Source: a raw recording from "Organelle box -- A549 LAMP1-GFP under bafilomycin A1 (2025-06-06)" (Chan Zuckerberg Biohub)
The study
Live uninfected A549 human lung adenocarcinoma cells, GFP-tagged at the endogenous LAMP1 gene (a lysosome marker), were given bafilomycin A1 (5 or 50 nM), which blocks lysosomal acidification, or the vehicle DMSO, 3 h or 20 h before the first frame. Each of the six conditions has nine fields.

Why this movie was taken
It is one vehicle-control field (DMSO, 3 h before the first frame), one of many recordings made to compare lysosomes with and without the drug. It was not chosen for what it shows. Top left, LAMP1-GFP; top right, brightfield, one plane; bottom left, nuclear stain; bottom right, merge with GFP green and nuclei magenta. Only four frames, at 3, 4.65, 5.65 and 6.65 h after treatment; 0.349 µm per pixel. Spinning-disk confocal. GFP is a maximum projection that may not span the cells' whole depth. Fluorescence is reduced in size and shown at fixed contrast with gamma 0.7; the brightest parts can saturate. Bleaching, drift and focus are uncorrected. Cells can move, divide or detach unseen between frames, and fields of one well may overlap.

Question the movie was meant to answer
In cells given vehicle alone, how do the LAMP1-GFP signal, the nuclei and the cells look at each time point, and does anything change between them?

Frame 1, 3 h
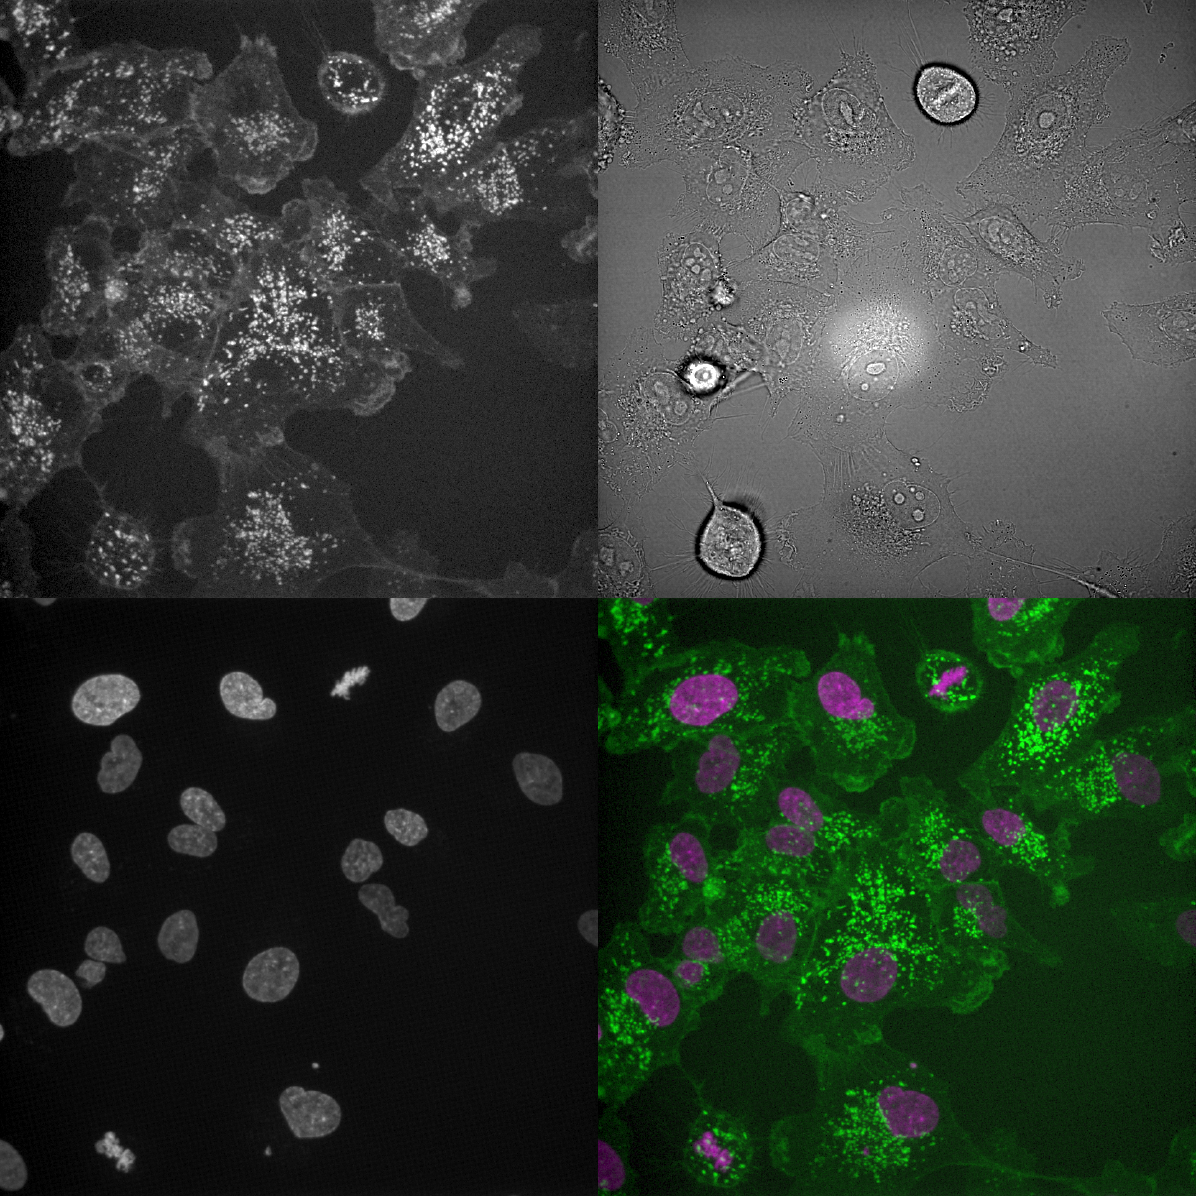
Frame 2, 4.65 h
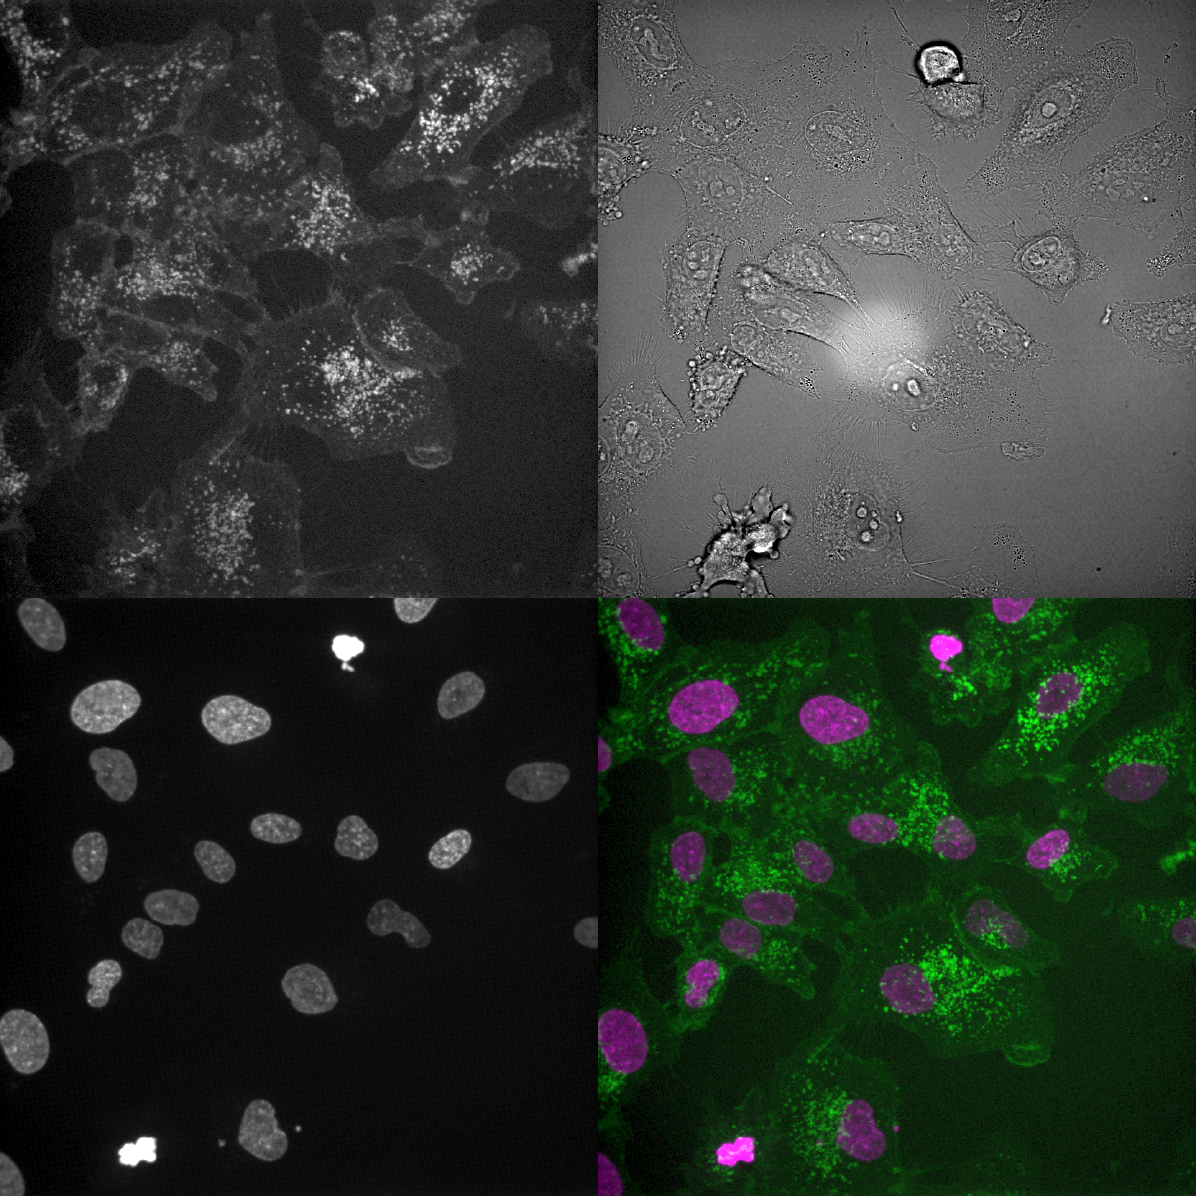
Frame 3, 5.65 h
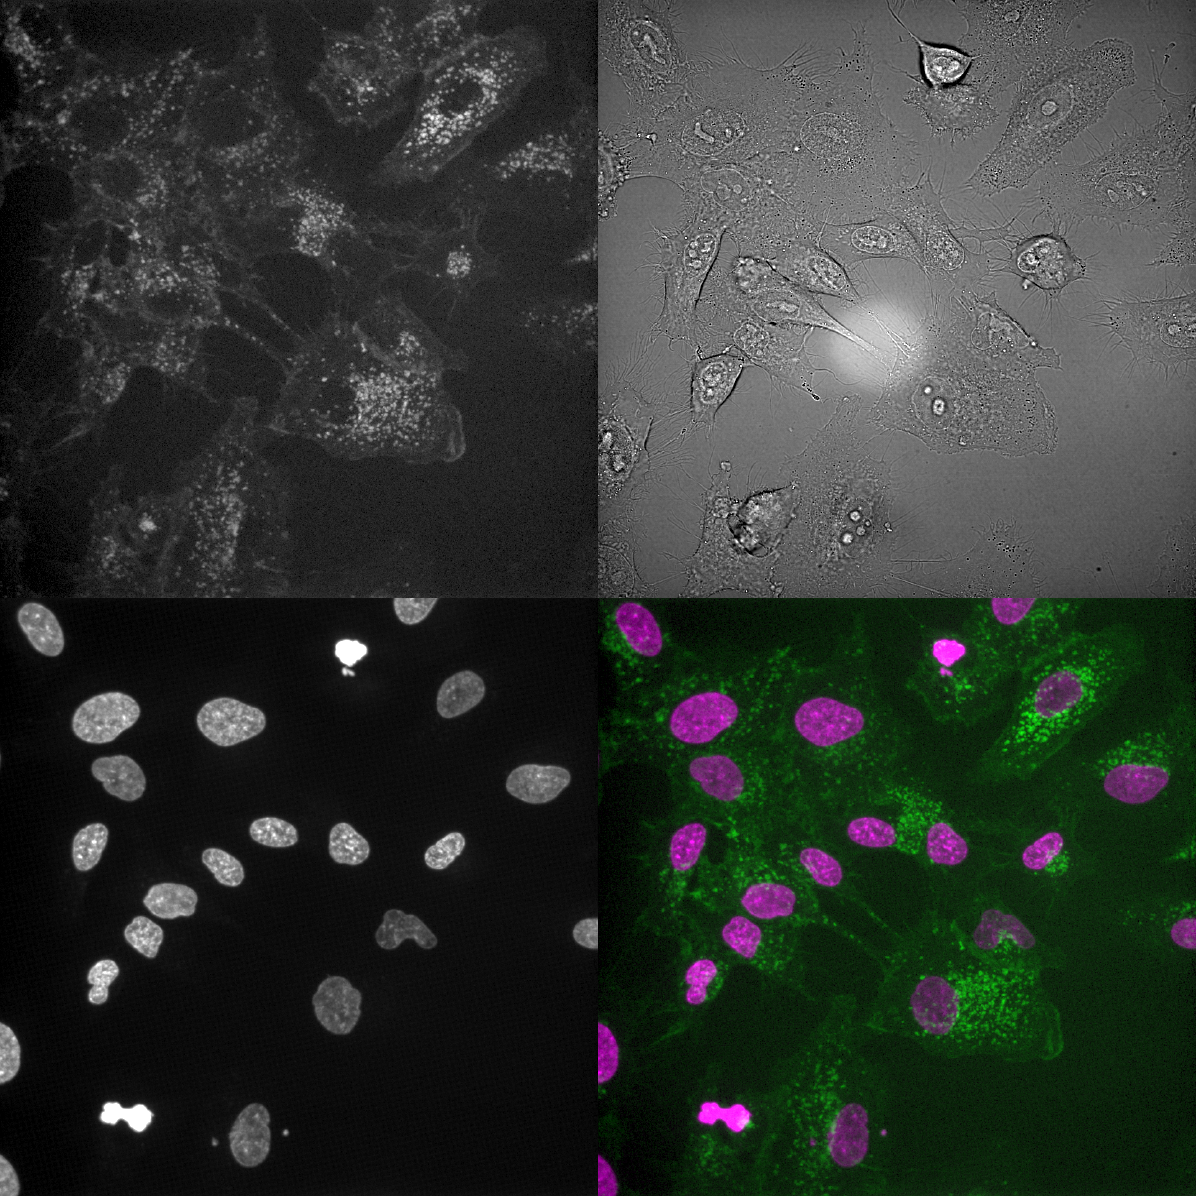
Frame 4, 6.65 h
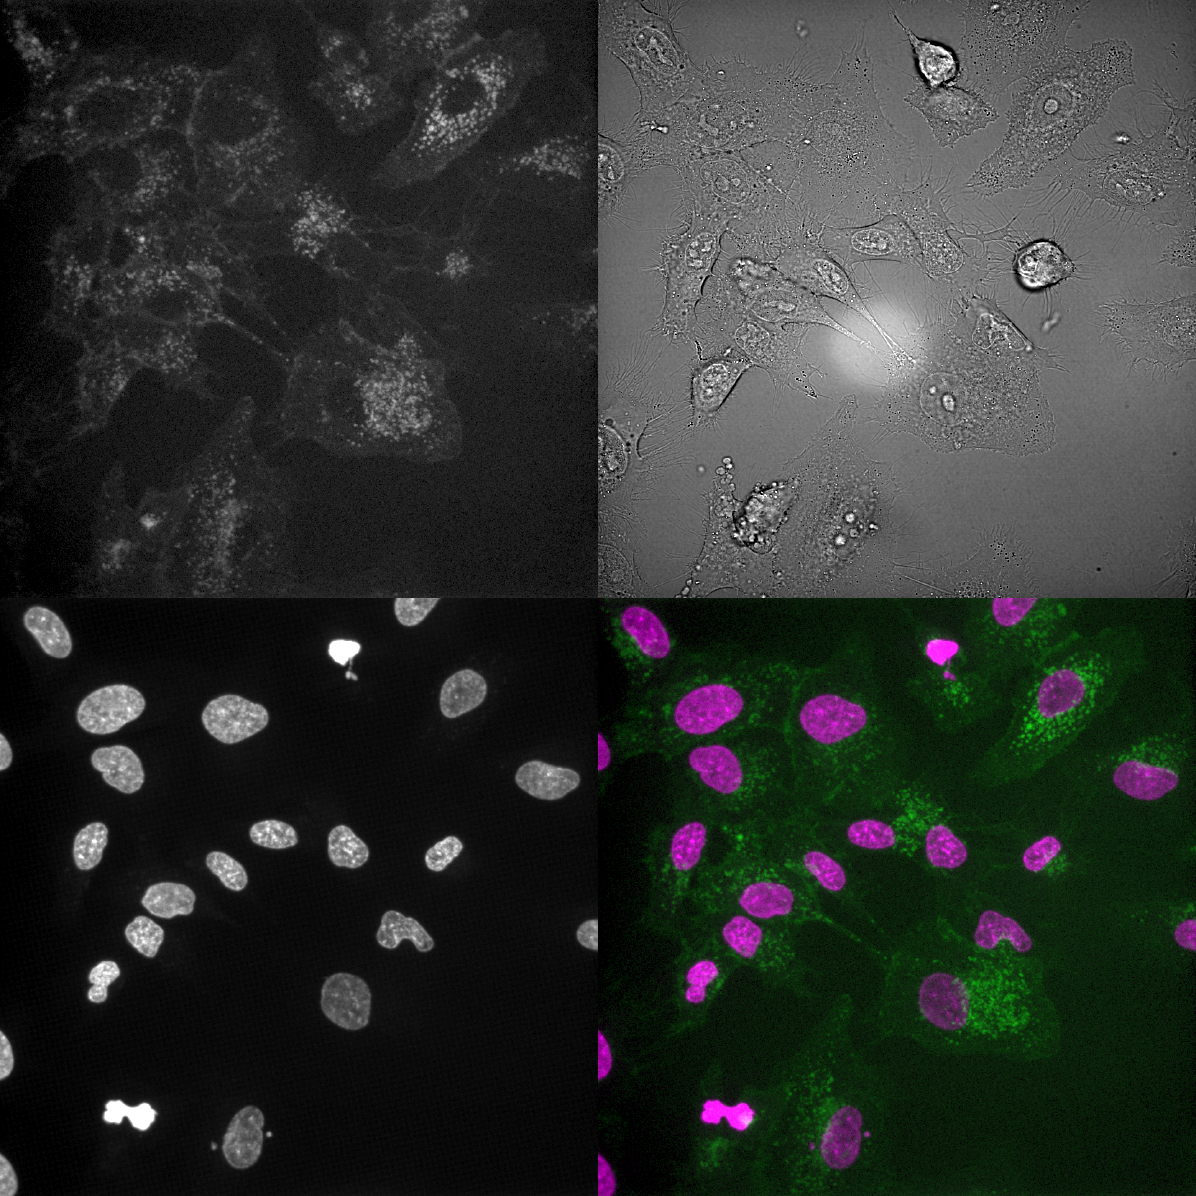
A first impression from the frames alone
Both mitotic cells fail to make two normal daughters, while interphase neighbours keep intact nuclei. Seen: at 3 h the upper cell has a metaphase-like plate and the lower one less aligned chromosomes. By 4.65 h neither has two separate, decondensing daughter nuclei, and the chromatin stays compact and saturated to 6.65 h. Known: a normal division from metaphase to decondensing daughters usually takes well under the 1.65 h gap. Inference: mitosis may be a vulnerable state under this dye, light and handling regime. That matters because these are vehicle controls. The count is only two cells, and spontaneous error or mitotic death is also possible.

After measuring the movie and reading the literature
Two control cells fail to separate their chromosomes
In one drug-free control field, both cells caught dividing (2 of 2) failed to form two separate daughter nuclei; one appears to have split its body anyway, leaving a spread half with lysosomes but no detectable nucleus, and the cause is not tested.

What cannot be settled comes first: the cause is untested. There is no unstained or unlit control, the record names neither dye nor dose, and no other opened movie (0 of 5) starts with a metaphase-like cell whose outcome could be scored.

What is seen is narrow but clear. In this one control field, 2 of 2 cells with condensed chromosomes at 3 h fail to show two separate daughter nuclei through 6.65 h. The first reader's observation is confirmed.

The upper cell adds a detail. By 4.65 h two touching bodies occupy its place. One is round and holds a compact chromatin mass with a small tag at the boundary. The other is flat, spread and LAMP1-positive, with a nuclear-channel maximum 10-20 times below the dimmest interphase nucleus. The simplest reading is that the cytoplasm divided while the chromosomes did not. Division was not filmed, so sisterhood is inferred; two attempts to test it, by bare ground and by LAMP1 sum, were inconclusive.

The lower cell blebs, then shows a joined dumbbell. Apoptosis in mitosis explains it about as well as cleavage through unseparated chromatin.

Projection and display were considered. GFP is a maximum projection, and the depth covered by the nuclear image is not stated, so a nucleus out of range is possible; brightfield, a single plane, shows none. The 1.65 h gap hides all events between the first two frames. Saturation makes later intensities lower bounds. Stain also rises about 2.8-fold in interphase nuclei, so brightness is not evidence of condensation by itself.

For a dye and light effect: no new mitotic figure after frame 1 in 6 of 6 fields by eye, and no rise in segmented nuclei (160 to 153, approximate). One bafilomycin field has a bridged division that ends in touching, lobed nuclei. Against it: abnormal nuclei exist in first frames elsewhere; both cells were in mitosis before recorded light; intervals are long; nuclei show no consistent shrinkage. Interphase cells also round up late, so a selective weakness of mitosis is not shown.

The nearest paper opened, PMC10509460, reports normal metaphases followed by severe bridges that obstruct segregation and cytokinesis under a far-red Hoechst dye plus light, with fewer bridges at wider intervals. What remains new is one apparent nucleus-free partner cell, itself expected when cleavage proceeds without segregation. The finding is a real, small example of a known kind and a caution for vehicle controls. Scoring all 54 fields and unstained wells would decide it.

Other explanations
1. Spontaneous segregation error or mitotic death in aneuploid A549: 0.3. For: bridged, lobed and fragmented nuclei at first frames elsewhere, though probably after staining. Against: 2 of 2 failures and no later mitoses, but numbers are tiny.
2. Apoptosis during mitosis before any division: lower cell 0.5 (blebbing, compact bright chromatin), upper cell 0.1 (the adjoining spread body stays intact for 2 h; its round, hypercompact partner could still be dying).
3. Flat body is a neighbour or pre-existing cytoplast that moved in during the 1.65 h gap: 0.12. Against: the ground around the mother looks empty at 3 h by eye and every neighbour has a stained nucleus. The numerical bare-ground and LAMP1-sum tests did not decide it.
4. Second nucleus outside the imaged depth: 0.05. Faint haze only; brightfield shows no nucleus.
5. DMSO effect: 0.05; no untreated field exists.
6. Display or projection artefact: under 0.03 for failure to form two nuclei; shape, brightfield and GFP agree.

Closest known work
Nearest: PMC10509460 (opened). SiR-Hoechst plus imaging light gives normal metaphase, then severe bridges that obstruct segregation and cytokinesis in four human lines, depending on dose, time and light. Same: normal-looking plate, then failed separation with a DNA dye present. Differs: far-red dye, other lines, 2-5 min imaging with fewer bridges at 5 min; no nucleus-free daughter in the passages read. Left as new: only the single apparent nucleus-free, spread partner.
PMC11830093 (opened): SRBD1 loss lets cells align, briefly start anaphase, then collapse into one mass. Same in kind; genetic cause; those masses start decondensing.
PMC10620154 (opened): strong blue light delays mitosis without death or severe abnormality in RPE1; milder, and speaks against light alone.
PMC5962532 (opened): SiR-Hoechst causes DNA damage and fewer mitotic entries; fits the lack of new mitoses, not the failure itself.
PMC11468280 (opened): 57 nM Hoechst 33342 inhibits proliferation.
PMC7231051 (opened): no match for the terms searched.
PMC2525683 (not opened, abstract): topoisomerase II loss gives nondisjunction with timely mitotic exit.
Nucleus-free daughters after topoisomerase II inhibition are recalled from memory only: a lead, not a test.

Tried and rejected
Saturation as the whole effect: rejected on shape and brightfield; intensities after frame 1 are lower bounds. Missed second nucleus: unlikely by contrast stretch and comparison with the dimmest interphase nucleus. Nuclear shrinkage as general damage: no consistent trend in six fields. Rising chromatin texture: small and confounded by stain brightness. Automatic bright-object detection missed the lower cell in frame 1 and fragmented other masses; fixed-window sums used instead. Bare-ground strip and LAMP1-sum tests of sisterhood: inconclusive. No new mitoses: by eye plus approximate counts, not full tracking; two coarse-grained nuclei in the 20 h DMSO field stay unchanged through all four frames and were not counted as mitoses. Literature searches for nucleus-free daughters: no direct match.

